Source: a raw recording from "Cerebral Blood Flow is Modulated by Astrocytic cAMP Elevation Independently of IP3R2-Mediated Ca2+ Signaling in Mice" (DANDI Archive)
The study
Astrocytes wrap the brain's blood vessels. The authors ask whether raising astrocyte cAMP with bPAC, a light-driven enzyme, changes vessel diameter, and whether calcium release through IP3R2 is needed.

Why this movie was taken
It is one of many recordings and belongs to the control group for the bPAC mice. The male, 12 weeks old, was under ketamine-xylazine; the file's strain field names an Itpr2 line, so its exact genotype is unsure. Somatosensory cortex is seen from above with a one-photon macroscope. Albumin-mScarlet labels plasma, so surface vessels are bright. Left: fluorescence. Right: smoothed change from the first 18 s, -5% (black) to +5% (white). Bright lines on both walls mean widening, dark lines narrowing; one of each means movement. Blue light is on from 18.9 to 19.9 s; dimming of all vessels then is a camera artefact. The clip is an excerpt, 0 to 119.2 s, 150 frames about 0.8 s apart, each averaging four raw frames. Sideways shifts were corrected and broad brightness changes divided out; slow, even vessel brightening can reflect background bleaching. Scale not recorded.

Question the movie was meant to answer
Without bPAC, do surface vessels change in diameter around a 1 s blue-light pulse, and if so, where and when?

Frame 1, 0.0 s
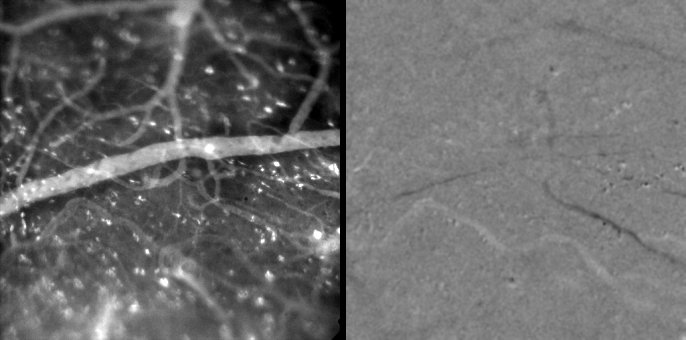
The pial vessels on the surface of the somatosensory cortex carry blood to and from the tissue below. Albumin-mScarlet stays mostly in plasma, so it outlines their lumens. The broad, bright trunk joined by several branches is probably a vein with its tributaries, and the fainter vessel arching below it is probably an arteriole, though nothing here identifies either directly. The scattered bright spots may be perivascular or meningeal cells that have taken up albumin.

Arteriolar smooth muscle sets vessel diameter by contracting and relaxing, while veins have little muscle and follow pressure and volume more passively. Astrocyte endfeet, unlabelled here, wrap vessels within the cortex and can release vasoactive signals. In bPAC mice, blue light would raise astrocyte cAMP; this control lacks the enzyme, so the pulse at 18.9 s tests for effects of light itself against spontaneous change under anaesthesia.

The bed is at rest but not perfectly steady. Relative to its average over the first 18 s, the arching vessel is slightly brighter along its whole course, while a thin oblique vessel below the trunk is darker. In vessels this narrow the signal follows the amount of labelled plasma, so either a wider lumen or fewer red cells could brighten one, and the reverse darken it. The trunk has a dark line mainly along its lower wall, which fits slight displacement or one-sided narrowing better than clear constriction.

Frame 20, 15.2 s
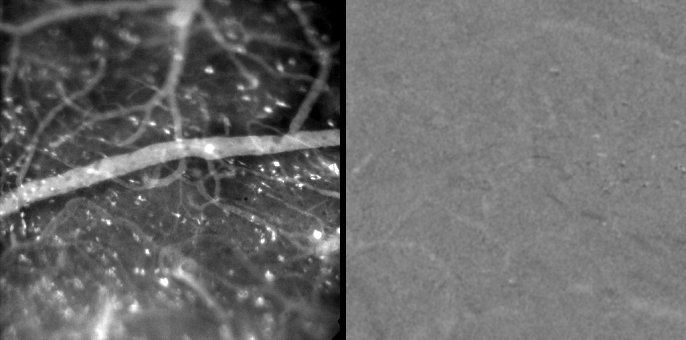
Patches of plasma-rich and plasma-poor blood probably run through the small pial vessels before any light arrives, with no lasting trend. The oblique vessel, dark at first, flickers mostly bright from about 4 to 10.4 s, is darkest at 13.6 s and is near its average now. Around 12.8 s the dark line continues beyond it as a winding path under and apparently across the trunk, so this is probably one long vessel. Its brightness does not change everywhere at once: the oblique stretch repeats what the segment above the trunk did about 0.8 s earlier, and the far limb of the arching vessel follows its limb near the field edge by a similar delay. Reversals within a second that keep their shape as they move suit blood flowing from that edge better than smooth muscle contracting and relaxing, though some diameter change may be mixed in.

The arching vessel tends to do the opposite, slightly dark around 10.4 s and brightest at 13.6 s. Such mismatch argues against a shared pressure swing or brightness artefact. It would fit red cells being shared unequally where branches part.

The trunk widens by a little under 1% around 8.8 to 9.6 s, on both sides near the junction, probably by passive filling, then returns. Any response to blue light must exceed these swings.

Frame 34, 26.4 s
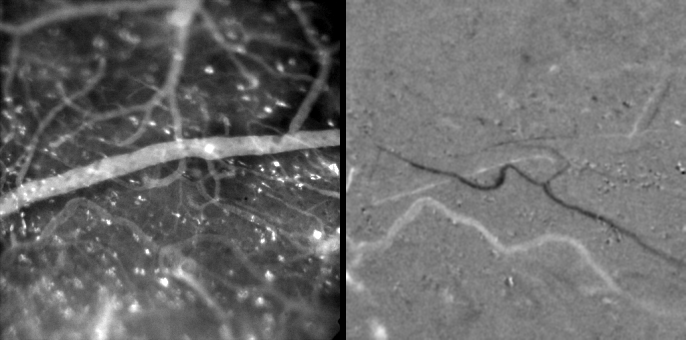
The small vessels switch states before and after the blue-light pulse, probably as the mix of plasma and red cells entering them changes. The arching vessel had darkened by 16.8 s, before the light, together with the winding vessel's end at the field edge, while the oblique stretch was slightly bright. The switch starts at 24.8 s: the winding vessel darkens above and across the trunk as its edge end brightens, and the darkness fills the oblique stretch by 26.4 s. The arching vessel brightens from the same edge, its far limb last. Both changes run inward from that edge with the delay of about 0.8 s seen before the pulse, so blood-borne contents explain them more easily than a spreading contraction.

The same opposition appeared at 0 and 13.6 s. It is stronger now, so an effect of light cannot be excluded.

The trunk shows the clearest change at the pulse. It widens by about 1% at 19.2 s and about 2% at 20.8 s, then is close to its earlier width by 26.4 s. Its walls move apart, so this is not only displacement, and it exceeds the swing of under 1% before the light. Light alone can dilate cerebral arterioles in mice without light-sensitive proteins [PMC5290324], and a vein could fill downstream of them, but one coincidence does not prove cause.

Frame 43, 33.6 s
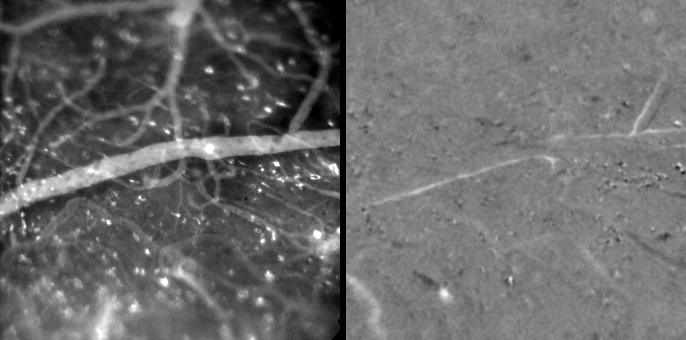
The two small vessels give up their opposing states almost together, as the difference in plasma content between them probably evens out. Both weaken briefly near 28.8 s, strengthen again around 29.6 to 30.4 s, and are close to average by 33.6 s, the oblique stretch last, as expected if the change reaches it from upstream. This phase lasts about 8 s, longer than the one at 13.6 s, and has not reversed, so there is no sign of a regular rhythm. A wide, blurred vessel beyond the arch brightens unevenly from about 24 s and is brightest around 28.8 s, with bright fronts that move along it away from the arch over a few seconds. Again the pattern looks carried by blood, more slowly.

The trunk widens a second time, from about 0.4% above its baseline at 27.2 s to about 1.4% at 33.6 s. Its lower wall before the junction and its upper wall beyond it brighten, with only weak darkening opposite, so the vein is probably filling a little while it also shifts slightly. This slower rise begins some 8 s after the pulse, and whether light influenced it remains unresolved.

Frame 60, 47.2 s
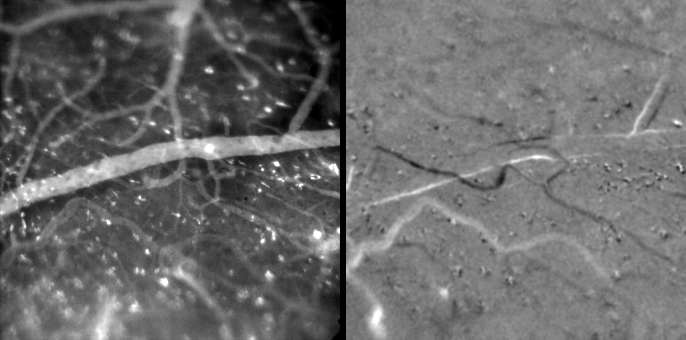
The small vessels switch states again, and the new state visibly moves along them. The winding vessel is bright along the loop below the trunk and the oblique stretch at 40.0 to 43.2 s, while its end at the field edge is dark. At 44.0 to 44.8 s that end turns bright just as the segment above the trunk turns dark. So darkness does not travel out of the edge end: it starts beyond it, reaches the loop by 44.8 s and spreads through the oblique stretch over the next 1 to 3 s. The arching vessel, dark at 43.2 s, brightens first near the same edge and then along its length. As earlier, both fronts travel inward, which fits plasma-poor blood entering one vessel and plasma-rich blood the other. A wave of contraction cannot be excluded.

In a small blurred vessel below the arch, a short dark slug keeps its sharp trailing end as it moves about 40 times more slowly toward that edge, and is gone by about 44 s. It looks like a packet of red cells in slow flow.

This strong opposition about 27 s after the pulse, without new light, favours a spontaneous origin. The trunk stays about 1.5 to 2% wider than at the start. Near the junction its lower wall is bright and its upper wall dark, so it is displaced as well.

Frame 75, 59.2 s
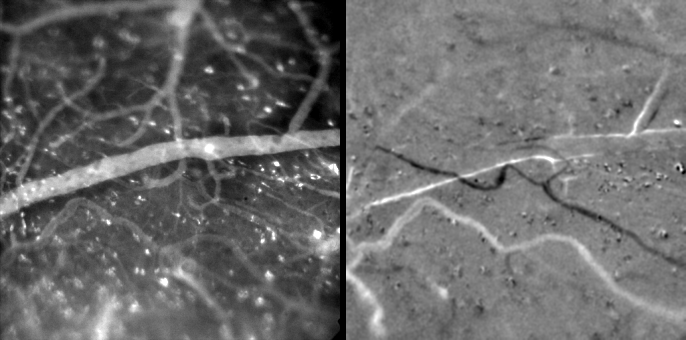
The small vessels pass out of one opposed state and into another, as red cells are probably shared out between them unequally again. Around 51.2 s the loop of the winding vessel is close to average while its oblique stretch is still dark, because the oblique stretch carries what passed upstream about 0.8 s earlier. After a pause nearer average at 52 to 55.2 s, darkness returns above the trunk from 56.0 s, and strengthens in the loop and then the oblique stretch until all are strongly dark by 59.2 s. A gradual change like this hides the delay, so the near-simultaneous darkening need not have another cause.

The arching vessel weakens, then brightens along its length as a broad band. Neither vessel fully reverses between peaks, which suggests a slow shift in what they carry or in average tone beneath the swings. The peaks near 48 and 59 s are about 11 s apart, but earlier gaps differed, so this is not a clear rhythm.

This opposition, 40 s after the pulse, is stronger than at 26.4 s, so that swing's size no longer suggests a light effect. The trunk widens again, from about 1.2% at 55.2 s to 3% at 59.2 s, more than during the pulse, while its bright lower and dark upper walls near the junction show that it also shifts.

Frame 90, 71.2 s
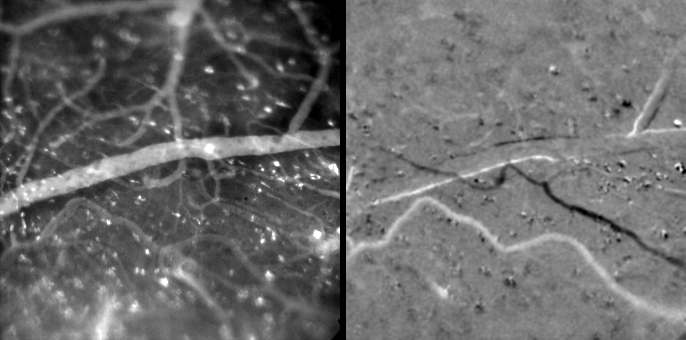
The two small vessels now hold opposite states instead of cycling through them, the winding one probably carrying plasma-poor blood or narrowed, the arching one plasma-rich or wider. Neither reverses in these 12 s, which supports the slow shift suggested earlier. A sustained difference could come from altered tone upstream changing how blood divides: in artificial networks red cells mostly enter the branch with more flow [PMC7571285].

Smaller changes ride on top and keep their order. By 71.2 s the winding vessel has paled above the trunk and in the loop while its oblique stretch is still as dark as before, as expected if the paler blood has yet to arrive there. The arching vessel's limb nearest the edge changes from a broad band to a narrower line at similar brightness, perhaps because plasma and cells are distributed differently across its lumen. The wide blurred vessel there, bright until 65.6 s, is near average by about 69.6 s.

The trunk narrows as that vessel fades, from about 3.4% above its starting width at 60.8 s to 1.3% at 71.2 s. It therefore rises and falls repeatedly, besides its slow displacement. More than 40 s after the pulse, neither change looks like a light response.

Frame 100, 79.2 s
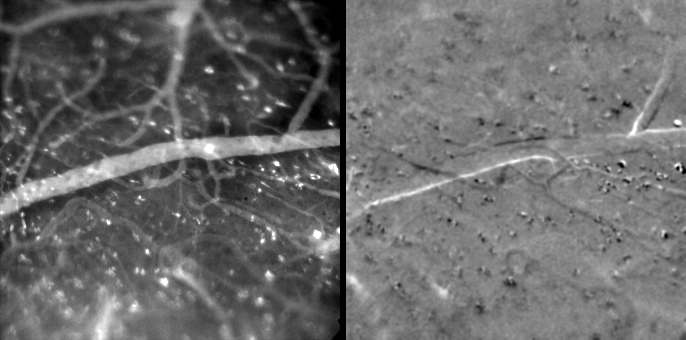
The two small vessels give up their opposing states, ending about 20 s of strong divergence, probably as blood of more even composition passes through. The arching vessel is still bright at 77.6 s and close to average by 79.2 s, dimming first at its edge limb at 78.4 s while its far limb is still bright. The winding vessel pales above the trunk at 77.6 to 78.4 s and in its oblique stretch about a second later. By 79.2 s a new dark stretch has already entered above the crossing while the oblique stretch is at its palest, so the two differ because they hold blood that entered at different times, not because muscle relaxes unevenly.

Vessels approaching average from opposite sides argue against a shared brightness change, and the trunk's wall lines stay sharp, so defocus is unlikely. A complete turnover within about two seconds, sweeping from the edge inward, is also fast for smooth muscle. The wide blurred vessel near that edge brightens again, at its own pace.

This release, almost 60 s after the pulse, fits irregular spontaneous activity. The trunk widens briefly to about 2.5% above its start at 74.4 s and is back near 1.9% by 79.2 s; its walls remain shifted.

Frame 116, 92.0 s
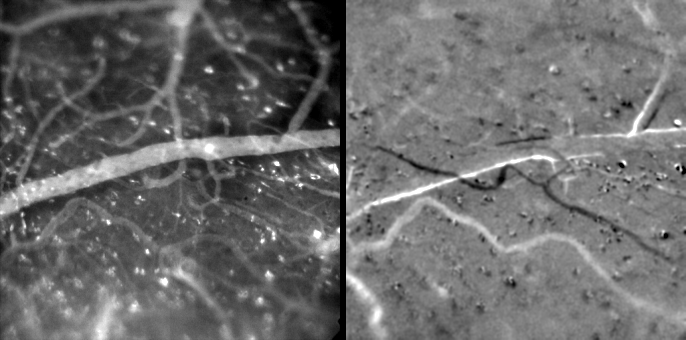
The two small vessels return to opposite states within about two seconds and then alternate quickly, probably as successive columns of plasma-poor blood pass down the winding vessel while the arching one receives the plasma-rich share. The opposition is strongest near 80.8, 85.6 and 92.0 s, and weakest around 88.0 s. Each column reaches the oblique stretch about 0.9 s after it passes above the trunk: at 91.2 s the segment above the trunk and the loop are strongly dark while the oblique stretch is still near average, and by 92.0 s the darkness fills it. The oblique stretch can thus look out of step at single moments, as at 81.6 and 89.6 s, although every front still runs away from the field edge.

Such close opposition, arising almost simultaneously near the edge, suggests a shared cause such as a branch point dividing red cells unequally. Models of haematocrit splitting can oscillate without any wall movement [PMC9270315]. A focus change fits poorly, because it would alter each vessel along its length at once. The wide blurred vessel also stays bright at 88.0 s, out of step with the arch.

More than 60 s after the pulse, this favours spontaneous activity. The trunk widens from about 1.9% to 3.9% above its starting width, and its stronger bright than dark walls show filling as well as displacement.

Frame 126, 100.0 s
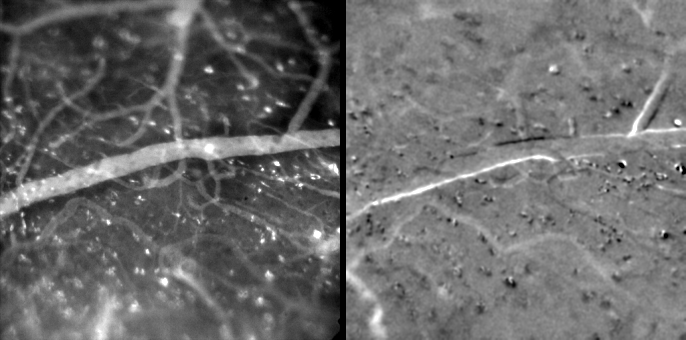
The two small vessels release their opposing states again, from about 96 to 100 s, probably as their plasma content evens out. The contrast falls steadily, leaving the arching vessel only faintly bright, its edge limb fading ahead of its far limb, and the winding vessel close to average by 100.0 s. At 98.4 s the segment above the trunk has paled a little more than the oblique stretch, which catches up by 99.2 s, so this release also moves inward from the field edge.

Just before it, the winding segment above the trunk pales at 93.6 s and darkens again at 94.4 s, while the oblique stretch does the reverse. Smooth muscle would rarely reverse this fast. The oblique stretch is simply repeating, about 0.9 s late, what happened upstream, so moving columns of blood explain the reversal without focus change or tissue motion.

Some 80 s after the pulse, this still favours spontaneous activity. The trunk narrows from about 3.9% to 2.6% above its starting width by 95.2 s, widens again by 97.6 s and is at about 3% by 100.0 s, so it too fluctuates on its raised level, while its walls stay displaced.

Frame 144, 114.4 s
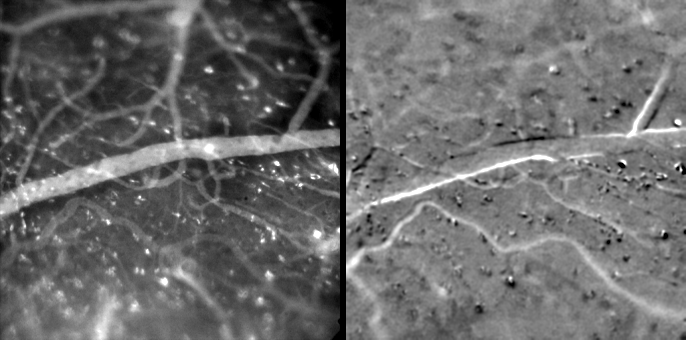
The two small vessels break their opposition: by 114.4 s both are bright, probably because both now carry plasma-rich blood or are slightly dilated. The pattern starts as before. The arching vessel brightens by 104.0 to 104.8 s while the winding vessel darkens, in several short columns up to 109.6 s. The oblique stretch recovers by 111.2 s and the arch is near average at 112.0 s. At 113.6 s the arch is bright again, and the loop below the trunk turns bright instead of dark, followed one frame later by the oblique stretch. The winding vessel's end at the field edge turns strongly dark at that moment. So the bright state again starts beyond the dark end and moves inward.

The edge end was also dark from 16.8 to 23.2 s and near 40 to 43 s, when the rest of the winding vessel was bright, but the arch was dark then. Blood is therefore not merely exchanged between these two vessels; a third supply probably takes part. The wide blurred vessel fades only after the switch begins, again keeping different timing.

The trunk widens from about 2.1% at 105.6 s to 4.4% above its starting width at 108.0 s, as steep a rise as the one during the pulse, without light. This weakens any claim that light caused the earlier one.

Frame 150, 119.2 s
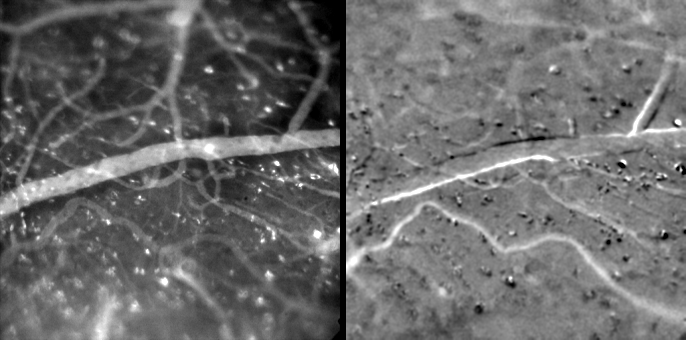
The two small vessels stay bright together to the end of the clip, probably still carrying plasma-rich blood, with or without mild dilation. The arching vessel keeps its bright line along its length, narrower than the broad bands it showed earlier, and the winding one's loop and oblique stretch remain faintly bright. The winding vessel's dark end at the field edge weakens but is still clearly darker than average at 119.2 s, and no darkness moves inward from it, so dark and bright can persist side by side along one path. The wide blurred vessel beyond the arch fades by 116.8 s while the arch stays bright, again out of step.

The trunk narrows from about 3.9% to 2.3% above its starting width by 116.8 s, then is near 2.8%. Beyond the junction its lower wall loses its bright line while its upper wall stays bright, so it is both displaced and still wider than at the start.

Overall, the small vessels of this control bed change irregularly before and long after the pulse, with patterns that move like blood contents rather than clear diameter responses. The vein widens by about 2% at the pulse but makes a similar or larger swing later without light, so no change is clearly attributable to light; one recording cannot exclude a small effect.

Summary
Pial arterioles set their calibre through smooth-muscle tone, while veins mostly follow pressure and volume. Albumin-mScarlet reports plasma in the lumens, and vessel types are inferred from form. Two small vessels, probably arterioles, kept changing brightness before and long after the pulse at 18.9 to 19.9 s. The winding one flickered bright at 4 to 10.4 s and darkened around 13.6 s. The arching one darkened by 16.8 s. They held opposite states at 26.4 s, neared average at 33.6 s, and diverged again at 47.2 s and from about 57 to 78 s. Opposition returned by 80.8, 92.0 and 104 to 109.6 s, then both were bright from 114.4 s to the end. Throughout, each change ran inward from the field edge, reaching the far part of either vessel about 0.6 to 1 s later, whether it brightened or darkened. Shifting plasma and red-cell content carried by flow explains this best, with diameter change possible beneath it. The trunk, probably a vein, widened by about 2% at the pulse, nearly recovered, then rose in swings to about 4% at 108 s while also being displaced.

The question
Partly answered. The trunk is where a diameter change is clearest: its walls moved apart from 19.2 s, peaked about 2% wider at 20.8 s and were nearly back by 26.4 s, against swings under 1% before. It rose as steeply at 105.6 to 108.0 s without light, and three other control recordings showed no consistent step, so light is not established as the cause. The small vessels vary already at 0 to 16.8 s, and their opposition at 26.4 s is exceeded at 59.2 and 71.2 s. Their brightness does not separate diameter from plasma content. An 18 s baseline and one recording leave small effects unresolved; light alone can dilate arterioles in other mice [PMC5290324].

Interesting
1. The two small vessels are often in opposite states (71.2, 92.0 s) but bright together at the end (119.2 s). Red cells may be shared unequally at branch points upstream, which models predict can oscillate without wall movement [PMC9270315]; vasomotion could also shift the split. The opposition is well seen and its cause is uncertain. Line scans giving diameter, red-cell flux and velocity in both vessels would decide.

2. Fronts cross about two thirds of the field along the winding vessel in about 0.9 s (24.8 to 26.4, 44 to 47, 91.2 to 92.0 s), while a dark slug in a small blurred vessel moves about 40 times more slowly (30 to 44 s). I am confident of the movement and fairly confident that blood carries it, though a conducted contraction remains possible. Comparing front speed with red-cell velocity, and imaging smooth-muscle calcium, would test it.

3. The trunk rises and falls in width by 1 to 2% on a slow upward trend (20.8, 60.8, 92.0, 108.0 s) while its walls shift in different directions along its length. Venous filling and slow tissue movement probably both contribute; I am fairly sure of both, unsure of their cause. Repeated pulses and sham trials, with breathing and blood pressure recorded, would show whether any swing follows light.

